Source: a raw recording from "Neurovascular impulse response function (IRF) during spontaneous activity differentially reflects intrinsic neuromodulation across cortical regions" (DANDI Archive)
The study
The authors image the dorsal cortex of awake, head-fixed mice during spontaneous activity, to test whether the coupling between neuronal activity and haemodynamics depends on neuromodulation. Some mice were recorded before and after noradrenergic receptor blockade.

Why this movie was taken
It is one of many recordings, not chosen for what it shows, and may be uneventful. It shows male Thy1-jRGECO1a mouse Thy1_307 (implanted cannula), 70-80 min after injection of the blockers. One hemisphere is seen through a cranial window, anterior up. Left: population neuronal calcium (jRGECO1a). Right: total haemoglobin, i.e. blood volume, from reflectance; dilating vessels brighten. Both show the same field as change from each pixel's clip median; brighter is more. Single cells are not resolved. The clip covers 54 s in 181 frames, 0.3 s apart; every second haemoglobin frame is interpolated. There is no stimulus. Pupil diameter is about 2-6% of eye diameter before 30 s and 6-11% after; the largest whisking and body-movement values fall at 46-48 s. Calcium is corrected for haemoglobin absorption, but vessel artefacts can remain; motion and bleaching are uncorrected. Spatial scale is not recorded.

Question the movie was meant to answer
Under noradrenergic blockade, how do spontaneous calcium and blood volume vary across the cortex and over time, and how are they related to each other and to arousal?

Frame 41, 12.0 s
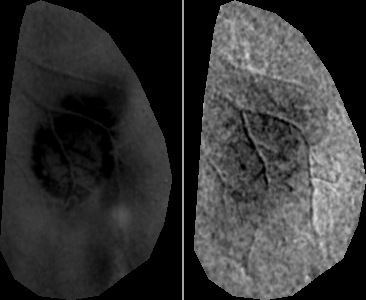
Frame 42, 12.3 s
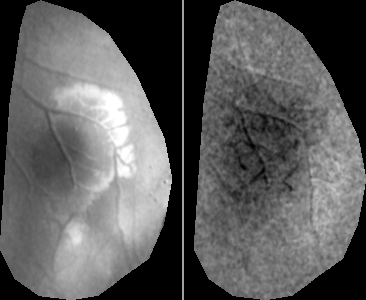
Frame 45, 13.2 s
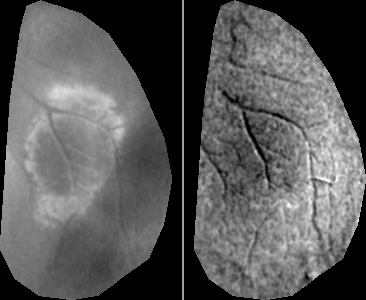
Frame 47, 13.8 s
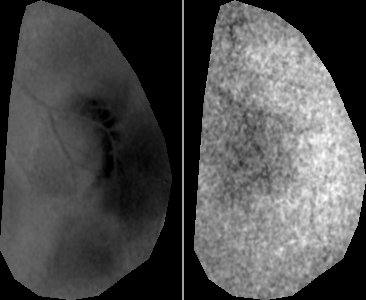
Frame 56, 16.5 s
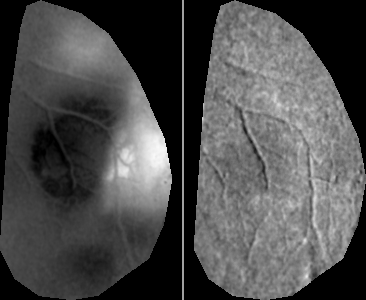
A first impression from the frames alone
The same rim shows the largest calcium change in both directions: brightest in bursts, darkest in down-states. Seen: the scalloped rim that outshines the interior at 0.0, 29.4, 36.0, 47.4 and 52.2 s is also the darkest ring at 12.0 and 24.6 s, and partly at 16.5 s, with nearly the same sharp edges. Population activity spreading through axons and scattered light normally has soft borders. Inference: each pixel may have a fixed gain, with the interior compressed relative to the rim. Possible causes are partial detector saturation, uneven jRGECO1a expression or baseline, or a correction that mixes pixels. If so, regional calcium amplitudes and coupling slopes would be biased in the territory with the strongest coupling. The interior's rise to 18-19% at 48 s rules out one fixed ceiling, so the cause remains open. A real cytoarchitectonic border with larger up/down swings is the biological alternative.

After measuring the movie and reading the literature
Bright cortical ring is probably a detector artefact
The sharp ring that brightens and darkens most is really two nested rings, an outer one in bursts and an inner one in quiet moments, which is what a recording that is too steep at one particular brightness would produce, although the raw brightness values needed to prove this were not available.

What could not be tested comes first: raw camera counts and resting fluorescence were not available, so the cause below is inferred.

In this mouse, population calcium in a central patch of cortex swings most along a sharp, scalloped rim. On its medial side the outer rim exceeded both the interior and the outside in 5 of 5 bursts, and the inner rim fell below both in 9 of 9 down-states; in the other blockade recording of the mouse the counts were 13 of 13 and 15 of 15.

It is not one rim. The bright ring peaks 43 px from the centre and the dark one at 38 px. Bright lies outside dark in 11 of 12 sectors here and 12 of 12 in the other recording, although a few sector radii are unreliable; a synthetic fixed-gain ring is displaced by only 0-2 px. Rim pixels also respond nonlinearly: the level at which they rise steeply climbs outward, from about -2% to +7%. In the medial sector 64 and 95 of 132 samples show this, against 5 of 132 in the fixed-gain null, but the data do not separate a jump from a kink, and some fitted steps in the main movie are negative.

The simplest account is a recording that is too steep over a narrow range of brightness. Cortex resting just below that range gains extra up-swings, cortex just above gains extra down-swings, and the brighter interior responds nearly normally, reaching 18%. A simulated brightness dome with one step is sufficient to give nested rings, though I chose its radius and size. At baseline the same mouse has no ring but an up-only central patch, as expected if less tissue reached that range; that single movie also differs in arousal. Another mouse has a displaced lateral band; two other mice show it weakly or not at all. Evidence from vessels is mixed. Blood volume has no ring.

So the first reader was right to suspect measurement and that a simple ceiling fails, but a fixed gain with a compressed interior does not fit: the interior is near normal and the rim exaggerated. A join between camera gain ranges is a candidate, at about even odds: the laboratory's methods paper names Andor sCMOS cameras at 16-bit depth, but not for this file. A biological territory with graded thresholds would also give nested rings and is kept at about 6%.

Calcium amplitudes at rim pixels in this mouse may be overstated by roughly half. The source paper could not be found. The decisive test is to plot raw counts: under this account, rim pixels should share one count at their transition.

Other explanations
1. Fixed gain per pixel (expression, F0): about 5%. Against: ring displacement in 11 of 12 and 12 of 12 sectors versus 0-2 px in a fixed-gain null; 64 and 95 of 132 step samples versus 5 of 132 in the null. The null has one ring width and noise level.
2. Plain interior saturation: about 5%. For: interior lower than rim in 5 of 5 bursts. Against: interior reaches 18.3% at 48.0 s, interior up-gain is near that outside, and a ceiling alone cannot make the rim exceed the outside cortex.
3. Biological territory with graded activation thresholds or a cytoarchitectonic border: about 7%. For: it too gives displaced rings, so displacement alone does not exclude it. Against: vessel-following edges and ring-to-patch change within one mouse, the latter confounded by arousal.
4. Haemoglobin correction or vessel artefact: about 3%. Against: HbT variability is smooth across the rim; separate channels untested.
5. Display, smoothing, median subtraction or frame selection: under 1% as the sole cause. The fixed-gain null shows no 5-px displacement, 0.8-1.5 px smoothing is smaller than the offset, and clipping flattens rim peaks instead of making them. The null did not repeat every conversion step.

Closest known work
Nearest opened: PMC9188588 (passages), sCMOS characterisation for artefact reduction. Same: states that its method does not correct possible camera nonlinearities. Differs: single-molecule microscopy; no intensity ring in dF/F. What is left as new is only this instance in a widefield calcium recording, which is an artefact report and not biology.
PMC11177117 (opened, passages): widefield system with the same indicator and wavelengths, single sCMOS, 16-bit depth, per-pixel division by the mean. Differs: no linearity calibration or ring artefact in the passages returned.
PMC6181368 (opened, passages): mosaic, uneven Thy1-jRGECO1a expression, a possible reason for uneven resting brightness; no ring in passages read.
PMC4416674 (search abstract only): nonlinear response of an X-ray pixel detector, corrected. Different detector.
PMC7647397 (search abstract only): scattered widefield fluorescence from a deep source can spread over 3-4 mm, so sharp activity borders are unexpected.

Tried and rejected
Ring offset in the baseline movie: no meaningful value (bootstrap -30 to +5 px), because the feature is a patch. Threshold against radius at baseline: rho -0.02. Sharp step over kink: not established. Vessel reversal between sessions: weak or mixed, so not used as proof. Upper displacement test in rec_16137785: none. A whole-circle average hides the effect because the ring is not centred on the chosen point; the medial sector was chosen after seeing the images, so all 12 sectors were then tested. Two searches for a published widefield calcium artefact of this form found none.

